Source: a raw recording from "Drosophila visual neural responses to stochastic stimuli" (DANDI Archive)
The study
The authors change ion channel expression in single neuron types of the fruit fly motion-detection circuit and ask how the timing of excitatory and inhibitory inputs to the direction-selective T4 (light edges) and T5 (dark edges) cells relates to the speed tuning of motion detection.

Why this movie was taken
It is one of many recordings of Mi1, an excitatory medulla input to T4, collected in control flies and in flies with the potassium channel slowpoke knocked down or overexpressed. This female carries slowpoke RNAi in Mi1. One panel: two-photon fluorescence (930 nm) of GCaMP6f in Mi1 neurons in the optic lobe of a living fly; brighter means more calcium. Visual stimuli were used in the session, but what was shown during this clip, and when, is not stored. The clip is an excerpt (raw frames 1811-2590 of 11577), 4 raw frames averaged per frame, about 0.31 s apart, 0 to 59.69 s assuming 13 Hz (the series header says 3 Hz, taken as an error). Averaging hides faster changes. Stored frames appear already motion-corrected, so black margins or jumps may occur; horizontal stripes or uniform background flicker are probably stray stimulus light. Fixed contrast, 1 px smoothing, no bleaching correction, enlarged 2x; scale not recorded, orientation may be rotated or mirrored.

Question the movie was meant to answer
Does GCaMP6f fluorescence in these Mi1 neurons change during the clip, and if so where, when and how similarly across the field?

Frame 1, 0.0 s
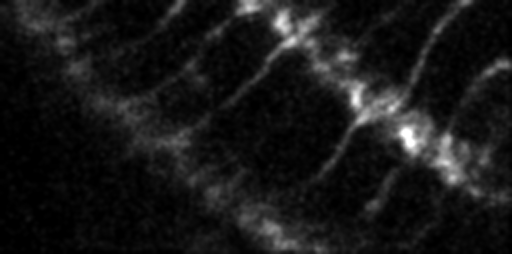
Mi1 neurons repeat once per medulla column, so neighbouring cells sample neighbouring points in visual space. Each normally receives input from lamina neurons such as L1, depolarizes when its point brightens, and releases acetylcholine onto T4, which compares the timing of excitatory and inhibitory inputs to compute motion direction. Here RNAi should reduce slowpoke, a calcium-activated potassium channel that helps repolarize the membrane. Its loss could alter the size or duration of Mi1 responses, although this clip alone, without a control, cannot show that.

The Mi1 arbors form two roughly parallel layers, with thin axons crossing the dark neuropil between them. Mi1 is known to arborize in M1 and M5, where it receives L1-like glutamate input, and in M9/10, its output region (PMC6845231). Axons leave the brighter layer on both sides, so it is probably the intermediate M5, and the dimmer layer is then M9/10 or M1. Several axons appear cut short, probably because they leave the optical plane.

GCaMP6f fluorescence is already uneven: one compact pair of swellings in the brighter layer outshines its neighbours, while the other layer is diffuse and weak. If this layer is M5, the pair is more likely thick input branches than output terminals. The unevenness could reflect higher calcium there, or simply more indicator, denser membrane or better focus. One frame gives no baseline, so ongoing activity remains undetermined.

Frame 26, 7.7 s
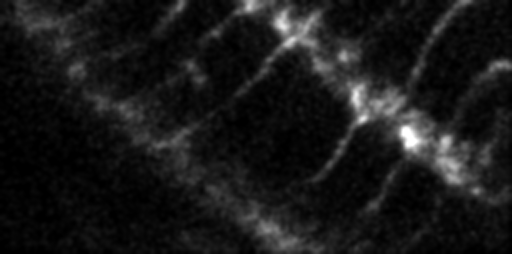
The Mi1 neurons show no calcium response over these 7.7 s. The paired swellings in the probable M5 layer stay the brightest and its neighbours keep their rank, changing by only a few percent. The small fluctuations are not carried from one frame to the next and are not shared between arbors, as expected of photon noise; a GCaMP6f response shared by several columns should raise their arbors together. The persistent bright pair favours a fixed difference, such as more indicator or denser membrane, over a passing burst of activity, although steadily higher calcium remains possible.

The thinnest axons drop in and out of view. One axon between the layers loses the stretch beside a small side swelling at about 3 to 5 s but shows it again by 5.2 s, and the long axon beside it can be followed to the dimmer layer in several frames. These axons are close to the noise, so such gaps say little about calcium.

Mi1 signals with graded voltage, and L1's glutamate is known to inhibit it, so steady fluorescence would fit stable input. Responses that were weak, or briefer than the sampling, could still be missed.

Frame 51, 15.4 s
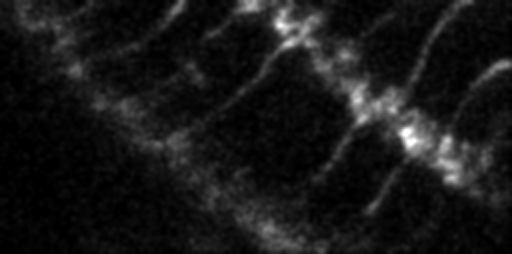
The Mi1 neurons still show no calcium response that stands out from frame-to-frame flicker. The paired swellings in the probable M5 layer, probably thick branches or boutons of one arbor, keep their lead although they have lost about 6% of their brightness since the start. Neighbouring columns keep their relative brightness, and the dimmer layer stays weak. A full-field brightening should drive many columns together, but no shared rise appears, and no single column departs upward from the rest.

The thin processes change slowly and in opposite directions. The axon near the small side swelling fades, and a beaded neurite at the end of the M5 layer, part of a branch that loops toward the dimmer layer, loses roughly a quarter of its brightness. Over the same time the next axon along becomes easier to follow toward the dimmer layer and the curved axon on the far side of M5 brightens by about a tenth and becomes more continuous. Neighbouring processes that drift in opposite directions without their arbors fit a slow change of focal depth better than calcium spreading through the cells.

Slowpoke channels open with depolarization and raised calcium, so their loss should matter most during strong responses. A quiet stretch like this therefore says little about the knockdown.

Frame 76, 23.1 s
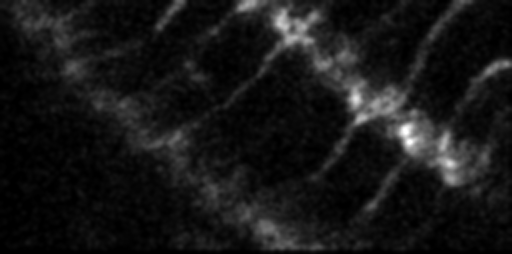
The Mi1 neurons again show no calcium response larger than the flicker between frames. The paired swellings in the probable M5 layer trade small differences in brightness while both slowly dim, now about 10% below the start. Neighbouring arbors and the dimmer layer lose a few percent or less.

The largest change is at the end of the M5 layer, where the beaded neurite drops to about half its starting brightness and nearly disappears, while the adjoining arbor dims by only about 7%. A fall in calcium would not be expected to erase one branch so selectively, so the branch has probably left the focal plane.

Each well-resolved arbor combines compact bright spots, some where the axon joins, with a fainter mesh of fine branches. GCaMP6f fills the cytoplasm, so thicker neurites hold more indicator in the focal volume. That probably explains much of the stable unevenness without needing different calcium levels. The long axon toward the dimmer layer shows a gap at 19.1 s, but such single-frame gaps are no larger than the noise in this faint process.

If the fly was viewing random flicker, which is not recorded here, columns could respond briefly and independently, and averaging could reduce those signals to noise. The absence of a shared rise therefore argues against a strong, sustained common response, not against all activity.

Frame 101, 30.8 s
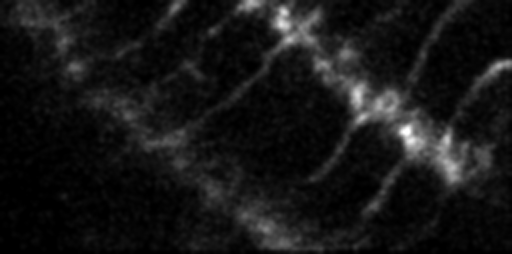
The Mi1 neurons remain without a clear calcium response halfway through the clip. In the probable M5 layer, the lower of the paired swellings looks dimmer than its partner at 30.8 s, but averaged over a few frames the two are equal, and neighbouring arbors do not follow, so this is within the flicker.

The axons carry the change instead. The curved axon beyond M5 is now about 30% brighter than at the start, and its neighbour on that side about a fifth dimmer, while their arbors stay within several percent of each other's slow trend. This one-way divergence fits slow drift in depth. The long axon shows a gap at 27.1 s and looks whole at 28.3 s, but this is within its noise. By 30.8 s the small "side swelling" looks more like a forked thin neurite running toward the dimmer layer, so it is probably part of a process passing through the focal plane, not a bouton.

Losing slowpoke could in principle make neurons prone to large spontaneous calcium swings. None is visible here, perhaps because other potassium channels hold the membrane stable or because the knockdown is partial; this clip cannot separate these.

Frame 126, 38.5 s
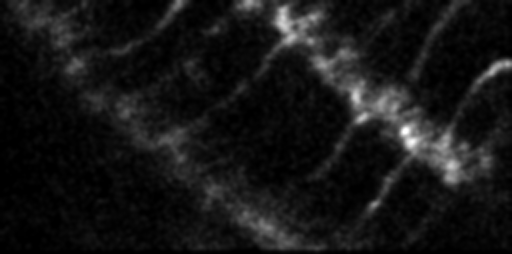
The Mi1 neurons still show no calcium response distinguishable from flicker. In the probable M5 layer, the lower of the paired swellings matches its partner again by 34.5 s and stays close to it through 38.5 s, so their rank is not changing. Both continue a slow common dimming, now about 16% below the start, which is too gradual for a visual response and probably reflects focus and some bleaching. Neighbouring arbors show no transient rise or fall, and the dimmer layer loses little.

The forked neurite continues to fade into a faint patch, while a nearby axon can be followed further toward the dimmer layer, again fitting slow movement in depth. The axon leaving the paired swellings shows a bright spot far from its arbor, sharp at 37.2 and 38.5 s. It is not new: it has been there since the start and has brightened steadily by about 40%, so it is probably a thickening or bend coming into focus rather than a sudden local calcium rise.

GCaMP6f binds calcium cooperatively, so it reports small changes near resting calcium poorly. Weak depolarizations, or hyperpolarizations that lower already low calcium, could therefore leave these arbors looking steady.

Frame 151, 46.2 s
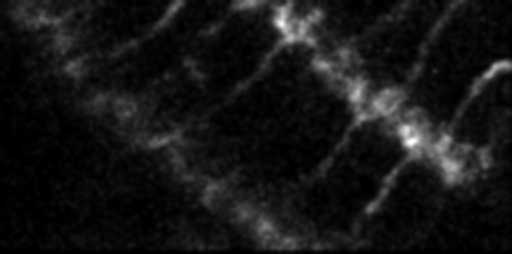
The Mi1 neurons still show no calcium response above flicker. In the probable M5 layer, the upper of the paired swellings looks slightly dimmer than its partner at 46.2 s, which is within the noise. The bright spot where the neighbouring arbor meets its axon does change lastingly: it has lost about a quarter of its brightness since the start, and its axon has faded with it, while the rest of that arbor has dimmed much less. A branch point sinking out of focus would do this; a fall in calcium should have dimmed the adjoining branches too.

The bright spot on the axon below the paired swellings keeps strengthening, now about half again as bright as at the start. A GCaMP6f transient from a brief calcium rise would decay instead, so this strengthens the case for a thickening or bend drifting into focus.

Where the long axon reaches the dimmer layer, a short neurite runs along the layer, looking sharpest at 40.9 and 46.2 s though its average brightness is unchanged; it is probably a terminal branch. If this layer is M9/10, it includes M10, where Mi1 contacts T4 dendrites; no clear calcium change appears at these possible output sites either.

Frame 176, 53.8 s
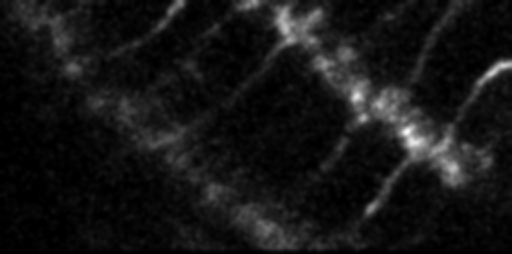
The Mi1 neurons still show no calcium response above flicker. The paired swellings in the probable M5 layer blur and resharpen without a transient, and neighbouring arbors and the dimmer layer do not rise or fall together.

The shifting focus instead reveals wiring. The curved axon on the far side of M5, now more than half again as bright as at the start, can be followed into the layer, and by 51.4 to 53.8 s its inner end runs close to the base of the axon leaving the paired swellings. The link between them has strengthened gradually over the last 15 s or so, along with both axons. These are probably two parts of one Mi1 trunk, which would cross M5 and give off side branches there, as Mi1 is known to do.

At the end of the layer, a faint mesh forms a ring around a dark centre at 52.6 s, and a similar ring shows in the arbor beside the paired swellings. Mi1 branches may be wrapping unlabelled neurites of the same column. The end mesh looks dim around 48.6 s, a dip of single frames within a decline of about 10% across this interval. Its neighbouring curved axon brightens meanwhile, which fits depth drift better than local calcium.

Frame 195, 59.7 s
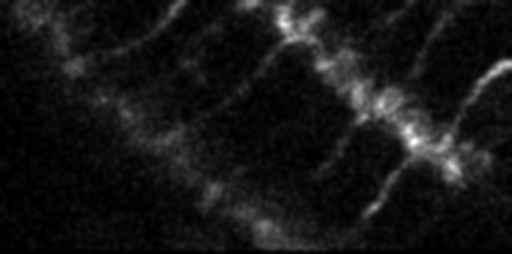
The Mi1 neurons end the clip without any calcium response above flicker, but dimmer than they began: the paired swellings in the probable M5 layer have lost about 20% and the M5 arbors together about 11%. The decline was smooth, and some arbors barely changed, so bleaching alone does not explain it; loss of focus probably adds to it. Neither the neighbouring arbors nor the dimmer layer shows a shared rise.

The axons show more of their paths. The one farthest from the paired swellings can be followed to a small knot in the dimmer layer; the knot itself has kept its brightness throughout, while the axon's upper part has come into focus. The long axon also reaches that layer, its far half fainter than at the start. This supports single Mi1 cells supplying both layers. The bright spot on the axon below the paired swellings is now a short stretch, with a faint continuation toward the dimmer layer at 55.7 s, so it is more likely a bend leaving the focal plane than a local swelling.

Over the minute, then, these cells show slow focus-like drift but no transient or shared calcium change. Stimulus-aligned averaging of each column, compared with controls, would be needed to find small, fast responses or any effect of slowpoke loss.

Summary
Mi1 neurons repeat once per medulla column. Each normally depolarizes when its point in visual space brightens and releases acetylcholine onto T4, which compares input timing to compute motion direction. In this fly, slowpoke RNAi should weaken a calcium-activated potassium current that helps end depolarization.

From 0 to 59.7 s, the GCaMP6f signal in the Mi1 arbors showed no transient above flicker. Frame-to-frame fluctuations were about 1% for the M5 arbors together, did not persist from one frame to the next and were not shared between arbors, as expected of photon noise. The paired swellings in the probable M5 layer stayed among the brightest structures but faded smoothly by about 20%. The other layer, probably M9/10 or M1, stayed weak.

The real changes were slow and one-way. The curved axon beyond M5 brightened by about 60% and a spot on the axon below the paired swellings by about 80%, while the curved axon's neighbour lost more than a quarter. A beaded neurite at the end of M5 lost about 70%, mostly between 8 and 25 s. Opposite trends without matching arbor changes suggest gradual depth drift, with some bleaching. Mi1 calcium therefore probably stayed near a steady level.

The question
The movie answers it: GCaMP6f fluorescence did change locally, steadily and in opposite directions in neighbouring processes, but no change can be confidently assigned to calcium. No rise is shared across columns or with the dimmer layer. Any response common to the M5 arbors was smaller than about 3% per averaged frame.

This quietness is not typical of Mi1 in this dataset. In clips from five other flies, two controls, two with slowpoke RNAi and one with overexpression, the arbors brighten and dim in clear transients, and much of that is shared across columns. Knockdown alone therefore does not silence Mi1. This fly may have been viewing a screen that gave these cells no drive, or may have been responding poorly. Weak flicker outside the cells could be stray screen light, but stimulus times are unknown. In published work a light step raises Mi1 calcium to a peak and then a plateau within 2 s (PMC6845231), which averaging to 0.31 s would not hide; very brief, weak or independent column responses remain possible. Steady fluorescence says nothing about the effect of slowpoke knockdown on response timing.

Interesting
1. The curved axon and the axon leaving the paired swellings appear to meet within M5, most clearly at 51.4-59.7 s, and brighten together as the focus drifts. They may be one Mi1 trunk giving off M5 branches. Confidence is moderate, since overlapping cells could look joined. Single-cell labelling with a depth stack would test this.

2. Some M5 arbors form a ring around a dark centre, as beside the paired swellings at 30.8 s. Similar, clearer rings appear in control and slowpoke-overexpressing flies, so they are probably normal Mi1 architecture. What lies inside is unknown; Mi1 branches may wrap unlabelled neurites of their own column. Confidence is moderate for the ring, low for its contents. Two-colour labelling with L1 or other columnar cells, or comparison with the connectome, would test this.

3. A thin forked neurite lies between the two layers at 15.4 and 30.8 s. Early in the clip it is part of a faint axon running from an M5 arbor to the dimmer layer, which then fades from focus, so it is probably a passing trunk with a short side branch. A similar fork appears in a slowpoke-overexpressing fly, so ectopic branching caused by the knockdown is unlikely. Depth stacks comparing control and RNAi flies would test this.

